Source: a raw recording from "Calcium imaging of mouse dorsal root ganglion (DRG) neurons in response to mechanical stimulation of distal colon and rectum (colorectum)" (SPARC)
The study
The authors remove mouse colorectum with its spinal nerves and T12 to S1 ganglia, keep them in Krebs solution at 32–34°C, and image ganglia while applying distension, mucosal shear or chemicals to the colorectum, to find which sensory neurons respond and where they lie.

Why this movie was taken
It is one of many recordings made to survey responses ganglion by ganglion. T12 ganglion, female, 17.5 weeks, zymosan group. VGLUT2 sensory neurons express GCaMP6f (brighter when calcium rises); few serve the colon. The file name indicates mucosal shear (fluid flow along the lining); onset times are not recorded. Top: widefield fluorescence, reduced in size. Bottom: same field, aligned, each spot's rise over baseline relative to its surroundings (black none, white 4%), lightly smoothed in space and time. It hides field-wide changes; focus shifts, movement or debris can light it up, and rings or crescents are probably dust. 175 frames, 0 to about 35 s (about 0.2 s apart, estimated from other recordings); one frame in 12 kept, so brief events may be missed. Scale not recorded.

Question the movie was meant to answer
Does calcium change in any neurons of this ganglion during the recording, and if so, where and when?

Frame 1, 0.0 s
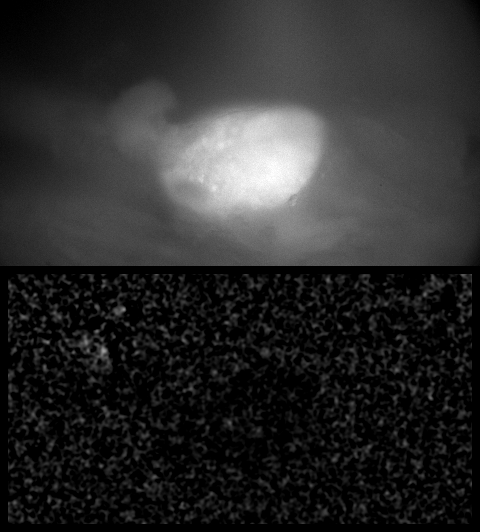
This T12 dorsal root ganglion holds the cell bodies of sensory neurons whose axons run out to peripheral tissue and in to the spinal cord. Colonic afferents are a small minority here. When fluid shear deforms the mucosa, mechanosensitive endings depolarize and fire. Spikes reaching the ganglion can invade the soma and open voltage-gated calcium channels, so GCaMP6f brightens within a fraction of a second and fades over a second or so as calcium is cleared. The experiment asks which somata, if any, are driven this way. Zymosan, used elsewhere to sensitize colorectal afferents, could raise excitability, but one recording cannot test that.

For now the ganglion appears largely at rest. Its packed VGLUT2 neurons give a bright oval of baseline GCaMP6f plus tissue autofluorescence, with individual somata resolved only as small bright points toward the side facing the dim neighbouring lobe; elsewhere out-of-focus light blurs cells together. One of two faint patches inside the ganglion is about 1% above its baseline, so one soma may already hold extra calcium; the other is closer to the noise. The stronger patches lie outside the ganglion, in dim tissue beside and beyond the lobe, so they are more likely movement or drifting debris than neuronal calcium. Whether shear has begun is unknown.

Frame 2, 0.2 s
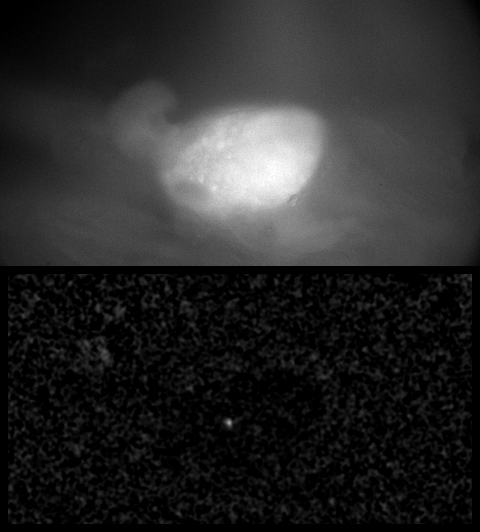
One neuron inside the ganglion is probably loading calcium. A compact, soma-like spot near the boundary between the resolved cells and the bright, blurred region now stands clearly above the noise, nearly 3% over baseline, while its neighbours stay flat. A focus shift or tissue movement should disturb many cell edges together, so an isolated rise fits spikes invading one soma and opening its calcium channels, though a drifting particle is not yet excluded. The stronger of the two faint interior patches at 0.0 s lies at this same place and was already about 1% up, so the rise was probably under way as the recording began.

The rise is only a few percent at most, probably because out-of-focus light from surrounding neurons dilutes the cell's own GCaMP6f signal. The patches outside the ganglion have faded, in line with their non-neuronal reading. Without a stimulus time, shear-evoked and spontaneous firing cannot be separated.

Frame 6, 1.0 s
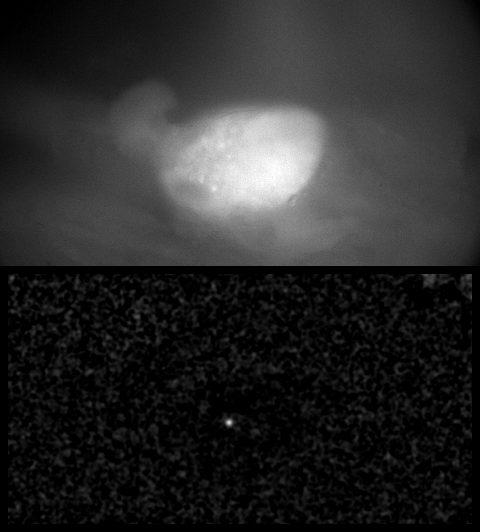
The same neuron keeps its calcium raised, and it remains the only convincing responder. Its spot climbs from 0.2 s to about 0.6–0.8 s, then holds near that level to 1.0 s, without moving or spreading to neighbours. Staying fixed and soma-sized for nearly a second makes a drifting particle less likely, and the flat surroundings still argue against a focus shift.

After one spike, GCaMP6f would normally peak quickly and start to fade. A climb followed by a plateau therefore fits a short train of spikes, each adding calcium before pumps and mitochondria have removed the last. Slow clearance from a large soma, or release from internal stores, could also prolong it, and individual spikes cannot be resolved here. Sustained firing would suit a slowly adapting mechanosensitive afferent under continuing flow, but spontaneous activity fits equally well.

A new broad patch at the far edge of the field, well outside the ganglion, is probably movement or uneven background rather than a neuron.

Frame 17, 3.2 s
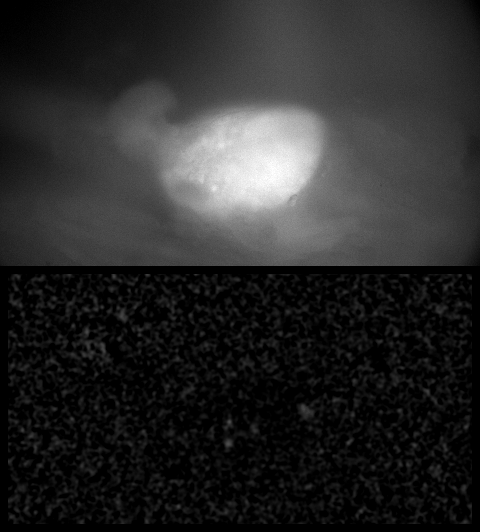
The first neuron is clearing its calcium while at least one more, probably two, begin to rise. Its spot dims steadily from about 1.0 s, halves within some 1.6 s of its peak, and still holds about a third of it at 3.2 s. This fits a burst that has slowed or stopped, with pumps and mitochondria removing a sizeable load, or with a few late spikes slowing the fall; if shear was on, the firing has adapted.

A second soma-sized spot close beside it emerges at 1.4–1.8 s, then overtakes it as it fades. The two coexist, so this is not the first cell sliding. A third, broader rise begins at about 2.0 s on the far, blurred side of the ganglion and peaks near 2.8 s; it is nearly twice as wide as the other spots, so it is probably a deeper, out-of-focus neuron, though slight tissue movement could contribute. A fainter spot between them is uncertain.

Staggered onsets could reflect different thresholds to a building stimulus, or independent spontaneous firing. Satellite glia can couple neighbouring DRG neurons in other work, but that would hardly explain the distant third site.

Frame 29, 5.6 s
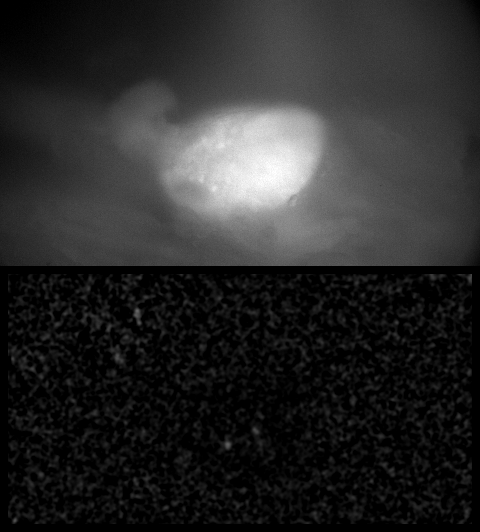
Activity passes between a few neurons rather than spreading through the ganglion. The second neuron peaks near 3.6 s and falls close to noise by 4.8 s, then rises again at the same place by 5.2–5.6 s. Repeated rises fit separate short bursts of spikes, with calcium cleared between them.

The uncertain site between the first and third neurons now looks real, because it persists and strengthens slightly. A new soma-sized spot joins it, emerging at about 3.6 s, peaking at 4.8 s while the second neuron is quiet, and halving within 0.6 s. That is a short burst followed by fast clearance. The older spot lasts to 5.6 s almost unchanged. Their separate places and time courses make them two cells rather than one signal split by tissue shift. The first and third sites sink to noise.

This staggered, recurring pattern weakens the idea of ordered recruitment by a building stimulus; independent intermittent firing fits better, though irregular responses to shear remain possible. New patches at and beyond the dim lobe's edge are probably movement.

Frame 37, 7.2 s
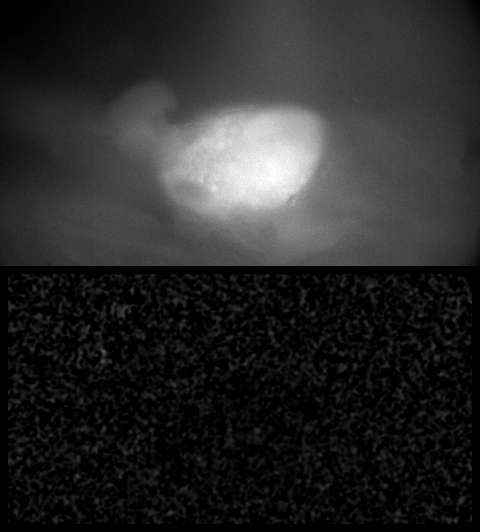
The ganglion falls nearly quiet as its last two active neurons clear their calcium. The second neuron's renewed rise crests around 5.8-6.2 s, is still clear at 6.4 s, and drops to near noise by 7.0 s. The surviving spot between the first and third neurons fades more gradually over the same period and is barely detectable at 7.2 s. Loss within about a second of the crest is what GCaMP6f would show if spiking stopped and pumps and mitochondria took over, with no new entry to replace what they remove.

The near-joint silence could mean that a shared drive paused, but two short, independent bursts could also end together by chance. No soma holds a plateau, so the sustained firing I considered at 1.0 s gains no support; any shear response here would be intermittent or adapting.

The patches beyond the ganglion vanish, then weak ones reappear, both displaced the same way, which suits moving tissue or bath material rather than fixed neurons.

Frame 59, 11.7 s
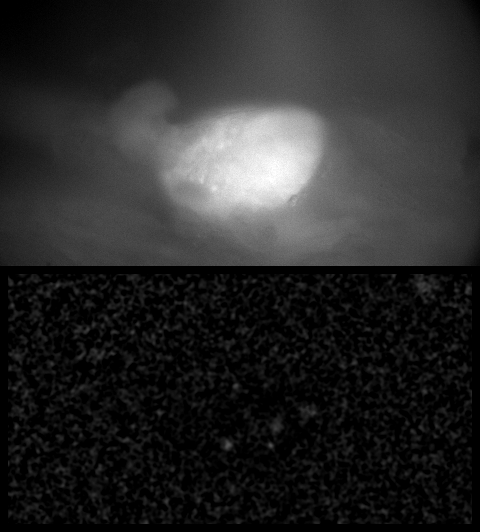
The ganglion stays nearly quiet until about 9.5 s, with only a faint flicker at the surviving spot between the first and third neurons, then activity returns at several sites. The second neuron starts its third burst: its spot re-emerges at the same place by 10.1 s, climbs to a crest near 11.3 s, stronger than its earlier two, and has begun to dim at 11.7 s. Climbing for over a second probably means repeated spikes renewed calcium entry.

Two fainter rises, a small one deeper in the blurred region and a broad one at the third neuron's site, emerge by 9.7–10.9 s. A small spot near the upper edge joins at about 10.9 s, and another appears between the two fainter sites by 11.7 s.

This closer clustering after a pause makes a shared drive, such as a change in shear, more plausible than it looked at 5.6 s, though independent bursts could still coincide. Movement is a rival for the faint rises: the ganglion slides slowly over these seconds, by well under a tenth of a soma's width. The resolved cells stay as sharp as before, and the second neuron's compact, repeated signal is convincing.

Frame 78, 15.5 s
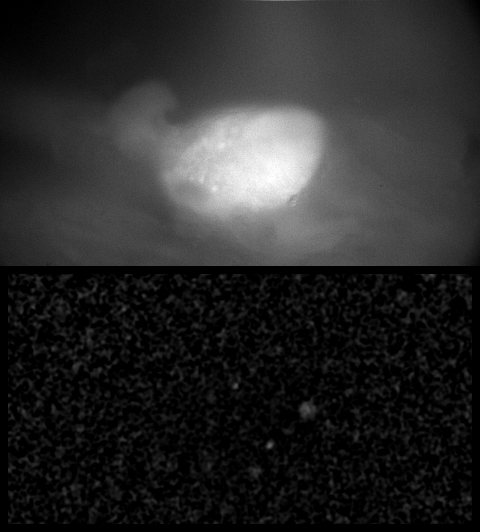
Firing now shifts to a different set of neurons, two of which hold their calcium raised for seconds. The second neuron ends its third burst: its signal halves within about 0.6 s of its 11.3 s crest and reaches noise by about 13 s, a rate that GCaMP6f and calcium pumps can account for once spiking stops.

As it drops out, the deeper neuron in the blurred region brightens at 12.3–12.9 s, crests near 2% and is lost by 13.7 s, like a short burst. The third neuron's site on the far side has instead been level since about 11 s and stays so to 15.5 s, probably an out-of-focus soma kept loaded by repeated spikes. A small spot in the blurred region behaves the same way. The small spot near the ganglion's upper edge stays up to about 14 s, dips, and partly returns by 15.1 s. A faint, broad rise is starting near the lower edge by 15.5 s.

Their separate time courses argue against one focus shift for the brief events, although the two flat signals began as the ganglion slid slightly and remain less certain. A common drive remains possible, but the cells plainly do not follow it in step.

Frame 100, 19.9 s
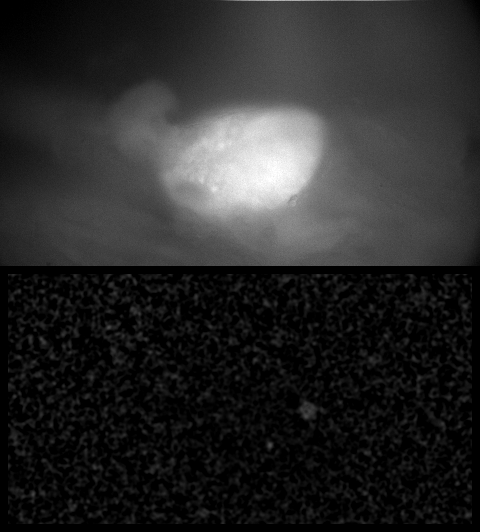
The ganglion now shows two kinds of activity: a brief calcium rise in one cell and plateaus in two others. The third neuron's site on the far side stays raised from 15.5 to 19.9 s with little change in size or strength. Since its GCaMP6f should fade within a second or two once firing stops, calcium entry is probably being renewed by repeated spikes, too closely spaced to resolve here. A smaller fixed spot in the blurred region also persists, fading only slightly by 19.9 s.

Near the ganglion's lower edge, the cell that was faint at 15.5 s crests near 16.5 s, weakens by 17.7 s and is lost by 19.1 s, as after a short burst. The upper-edge spot drops to noise by 16.3 s.

The plateaus would suit slowly adapting afferents under steady flow, or tonic spontaneous firing. Their flatness also fits a slow focus change, so they are less certain than the lower cell's transient. A crescent beside the dim lobe at 19.1 s is probably tissue movement.

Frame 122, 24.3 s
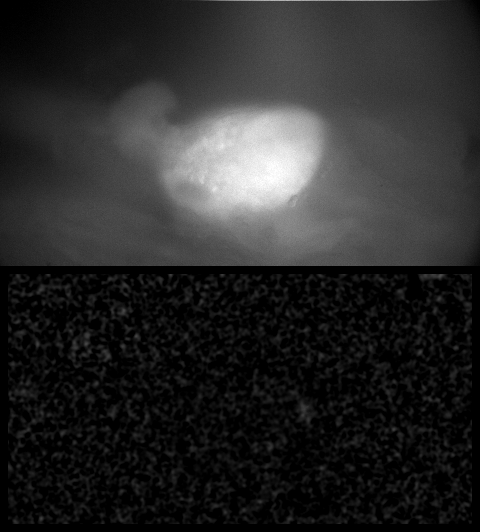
The ganglion is winding down: its two plateau sites lose their signal together, with one brief rise on the way. In the blurred region, the deeper neuron that burst at 12.3–12.9 s fires again: its soma-sized spot returns at the same place at 20.7–21.3 s, weaker than before, and is gone by 22.1 s. A second brief, well-separated rise in one cell fits intermittent short bursts, with pumps clearing the calcium in well under a second.

The smaller plateau cell fades slowly but remains faintly visible to about 24 s. The third neuron's site on the far side holds until about 21.5 s, then weakens and looks more diffuse, though a trace remains at 24.3 s. GCaMP6f should fade within a second or two after spiking stops, so such a lingering decline could mean firing is thinning out, as in an adapting afferent or a tonic discharge running down. The two sites decline over the same seconds, however, which a slow focus or position drift would also produce, so drift is a serious rival for both. The brief middle rise is harder to explain that way.

Patches beyond the dim lobe at 23.5 s are probably movement or dust, not neurons.

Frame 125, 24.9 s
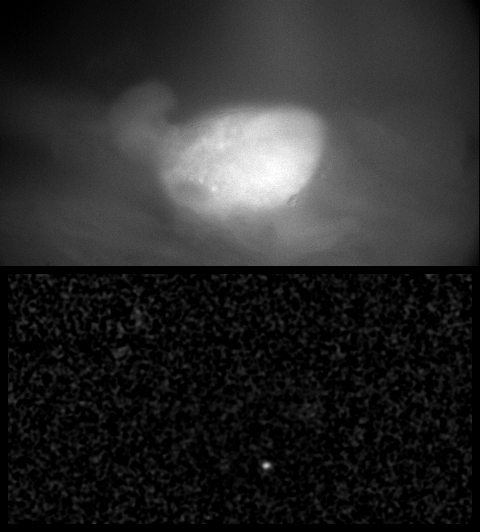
A neuron near the ganglion's lower edge has started a strong, fast calcium rise, ending the wind-down. Its site is at noise at 24.3 s, faint at 24.5 s, distinct at 24.7 s and brightest at 24.9 s. This onset fits spikes invading the soma and opening calcium channels faster than pumps can remove the calcium. The continuing climb suggests a short train, though smoothing in time could stretch a single-spike rise. The compact, strong signal probably means this soma lies shallower than the broad sources.

The spot keeps its place while neighbouring cells stay flat, which argues against focus change or drifting debris, even though the whole ganglion jolts slightly at 24.7 s, by a small fraction of a soma's width. It lies about two soma widths from the cell that fired near 16–18 s, so this is a different neuron and not a repeat burst.

Meanwhile the far-side site fades almost to noise, its firing probably ended. One cell starting alone does not show a ganglion-wide drive, and a link to shear remains unknown.

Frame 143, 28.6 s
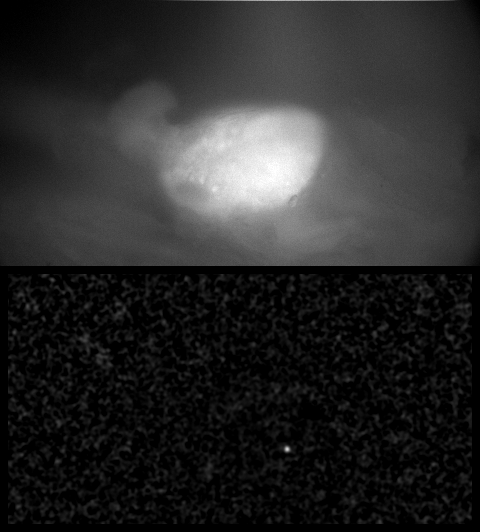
The lower-edge neuron finishes its burst and clears its calcium just as a second neuron nearby starts up. Its GCaMP6f signal keeps climbing to a crest of about 5% at 25.3–26.1 s, more than a second after onset, which supports a short train of spikes over a single one. It halves within about 1.2 s of the crest, is faint by 28.0 s and gone by 28.6 s, as expected once entry stops and pumps and mitochondria take over.

The second soma, slightly deeper into the ganglion from that edge, appears at 26.8–27.0 s, is distinct by 27.4 s and stays bright to 28.6 s. Both cells are visible together for about a second and neither moves, so this is not one particle drifting. The compact signal probably means a shallow soma, still firing.

Cross-excitation between neighbouring DRG neurons is known from other work, but a lag of more than two seconds suits separate drives better. The second neuron from the start of the recording flickers weakly near 25.5 s; otherwise cells stay quiet. The far-side site sinks below its baseline from about 27.6 s, which no burst of spikes would cause, so slow drift probably shaped part of its earlier plateau. Shear-evoked and spontaneous firing remain indistinguishable.

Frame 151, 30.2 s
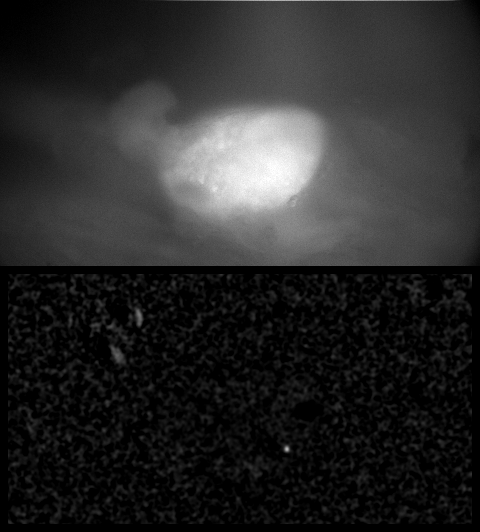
The second lower-edge neuron keeps its calcium raised, probably because it is still firing, though it has passed its crest. Its compact GCaMP6f signal strengthens to about 29.0–29.2 s and is roughly a quarter weaker by 30.2 s, more than 3 s after it appeared. The first cell had lost half its signal within 1.2 s of its crest, so this slower fall suggests that calcium entry still offsets part of what pumps and mitochondria remove. Slow clearance after a strong burst could also explain it. The small, fixed site makes focus drift a poorer explanation than it was for the broad plateaus.

No other neuron convincingly joins in, although a diffuse haze appears near the lower edge at about 30.0 s. On the blurred far side, the third neuron's area stays below its baseline, which fits slow focus drift or tissue movement. Paired streaks around the dim lobe at 30.0–30.2 s probably reflect movement too.

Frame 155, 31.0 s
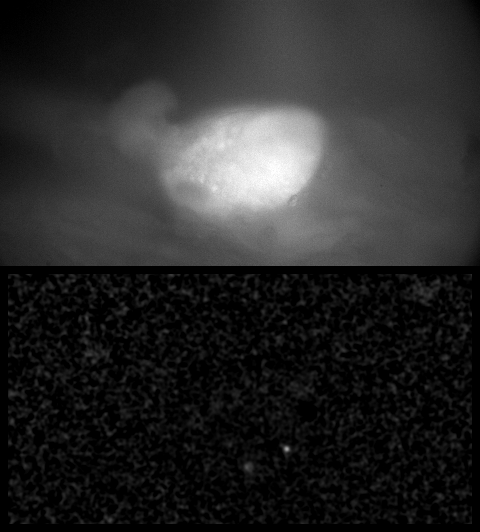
A further soma near the ganglion's lower edge probably begins to load calcium while the second lower-edge neuron slowly loses its own. The new signal is barely above noise at 30.6 s, gathers through 30.8 s and is soma-sized at 31.0 s. This gradual rise fits the first spikes of a train opening calcium channels. Its softer spot could mean a deeper cell, or simply a weak beginning. It lies about three soma widths from the first lower-edge neuron, so it is a different cell, not that one firing again.

The second neuron stays fixed and distinct but is slightly dimmer than at 30.2 s, about 4 s after onset. Its firing is probably thinning, so pumps and mitochondria slightly outpace entry, although slow clearance alone could contribute.

The far-side area remains below its baseline, while the streaks beside the lobe disappear, so some tissue movement continues. That leaves the new rise provisional, but a compact rise beside a steady neighbour is hard to make by movement alone. The two cells' opposite trends favour separate firing, not a shared drive in step.

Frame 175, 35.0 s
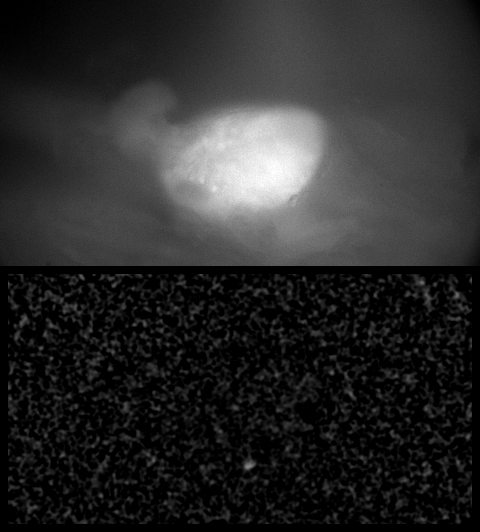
The newly loading lower-edge soma becomes the dominant active neuron, while the second lower-edge neuron runs down unevenly. The new site is strong and compact by 31.6 s, holds a level of nearly 4% from about 32 to 33.8 s, then falls to about two-thirds of that at 35.0 s. A rise held this long probably means repeated spikes renewed calcium entry, with firing now thinning. This supports the onset I called provisional at 31.0 s.

The second neuron dwindles from 31.6 s, brightens briefly again at 33.2–33.4 s, and is faint but not fully cleared at 35.0 s. The late bump fits a few extra spikes on a slow decline; without them, its tail could be slow clearance by pumps and mitochondria. Faint rises near the resolved cells at about 32–33 s, one at the second neuron from the start of the recording, are too weak to interpret. The far-side area stays below baseline.

The recording ends with one clear responder. Overall, a few somata probably changed calcium, the lower-edge cells most convincingly, in staggered bursts and plateaus. Without shear times, adapting mechanosensory responses cannot be separated from spontaneous firing, nor can these cells be identified as colonic.

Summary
DRG somata report firing indirectly: spikes arriving along the axon can open calcium channels, GCaMP6f brightens, and pumps and mitochondria then clear the calcium. In this T12 ganglion, about ten fixed, mostly soma-sized sites probably did this in turn while most neurons showed no detectable local rise. One soma was already rising as the recording began, peaked near 0.8 s at about 4% and faded over several seconds. A close neighbour fired three times, peaking near 3.6, 6 and 11.3 s, and one or two cells deeper in the ganglion were raised near 4.8 s. The ganglion was nearly quiet from about 7 to 9.5 s. A deeper neuron then fired briefly at 12.5 and again at 21 s, and a lower-edge cell near 16.5 s. A broad far-side source held a plateau from about 11 to 22 s, but slow drift may explain it. The clearest activity came late, near the lower edge, in three separate cells: one burst from 24.5 to about 28 s, a second soma raised from 26.8 s and almost cleared by 35.0 s, and a third from 30.8 s, still well raised at the end.

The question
Partly answered. Calcium very probably changed in a few neurons, most convincingly at 0.2–3 s and near the lower edge between 24.5 and 35.0 s. The frames at 1.0, 24.9, 28.6 and 31.6–33.6 s show compact, fixed, soma-sized rises with flat surroundings, and the ganglion moved by only a small fraction of a soma's width. The far-side plateau (15.5 s) is doubtful: it is broad, began during a slow slide of the tissue, and the same area sank below baseline from 27.6 s to the end. The patches outside the ganglion are probably movement. The movie cannot show that shear caused any rise or that these cells serve the colon, and the contrast measure would miss a ganglion-wide change. In the other recordings of this ganglion, including two with probable distension, equally staggered rises occur, and three of the sites seen here (the cell that fired three times, the 4.8 s cell and the upper-edge spot) are active again. That supports fixed cells but argues that much of this activity is not specific to shear.

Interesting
1. Active somata took turns rather than rising together. This could mean independent spontaneous firing, as seen in inflamed DRG elsewhere [PMC11017743], or shear afferents with different thresholds and adaptation. Sure of the staggering, unsure of the cause. Test: timed, repeated shear with no-flow periods, then nerve block or colon disconnection.

2. Calcium time courses differed: two brief events lost half their signal within about 0.6 s of the peak and the 24.5 s burst within 1.2 s, but the next lower-edge cell needed about 3 s. The cells may differ in firing pattern, or in calcium buffering and clearance. Fairly sure of the difference. Test: record spikes during imaging, and compare decay after matched electrical stimulation.

3. The lower-edge soma raised from 26.8 s coincides with a site active in a second shear recording of this ganglion, but not in the two distension recordings. Mucosal afferents elsewhere respond to shear and not distension [PMC6513768], so it is a candidate, though chance intermittent firing could give the same pattern. This is a guess. Test: repeat shear and distension with known onsets in one focal plane, and retrograde label from the colon.

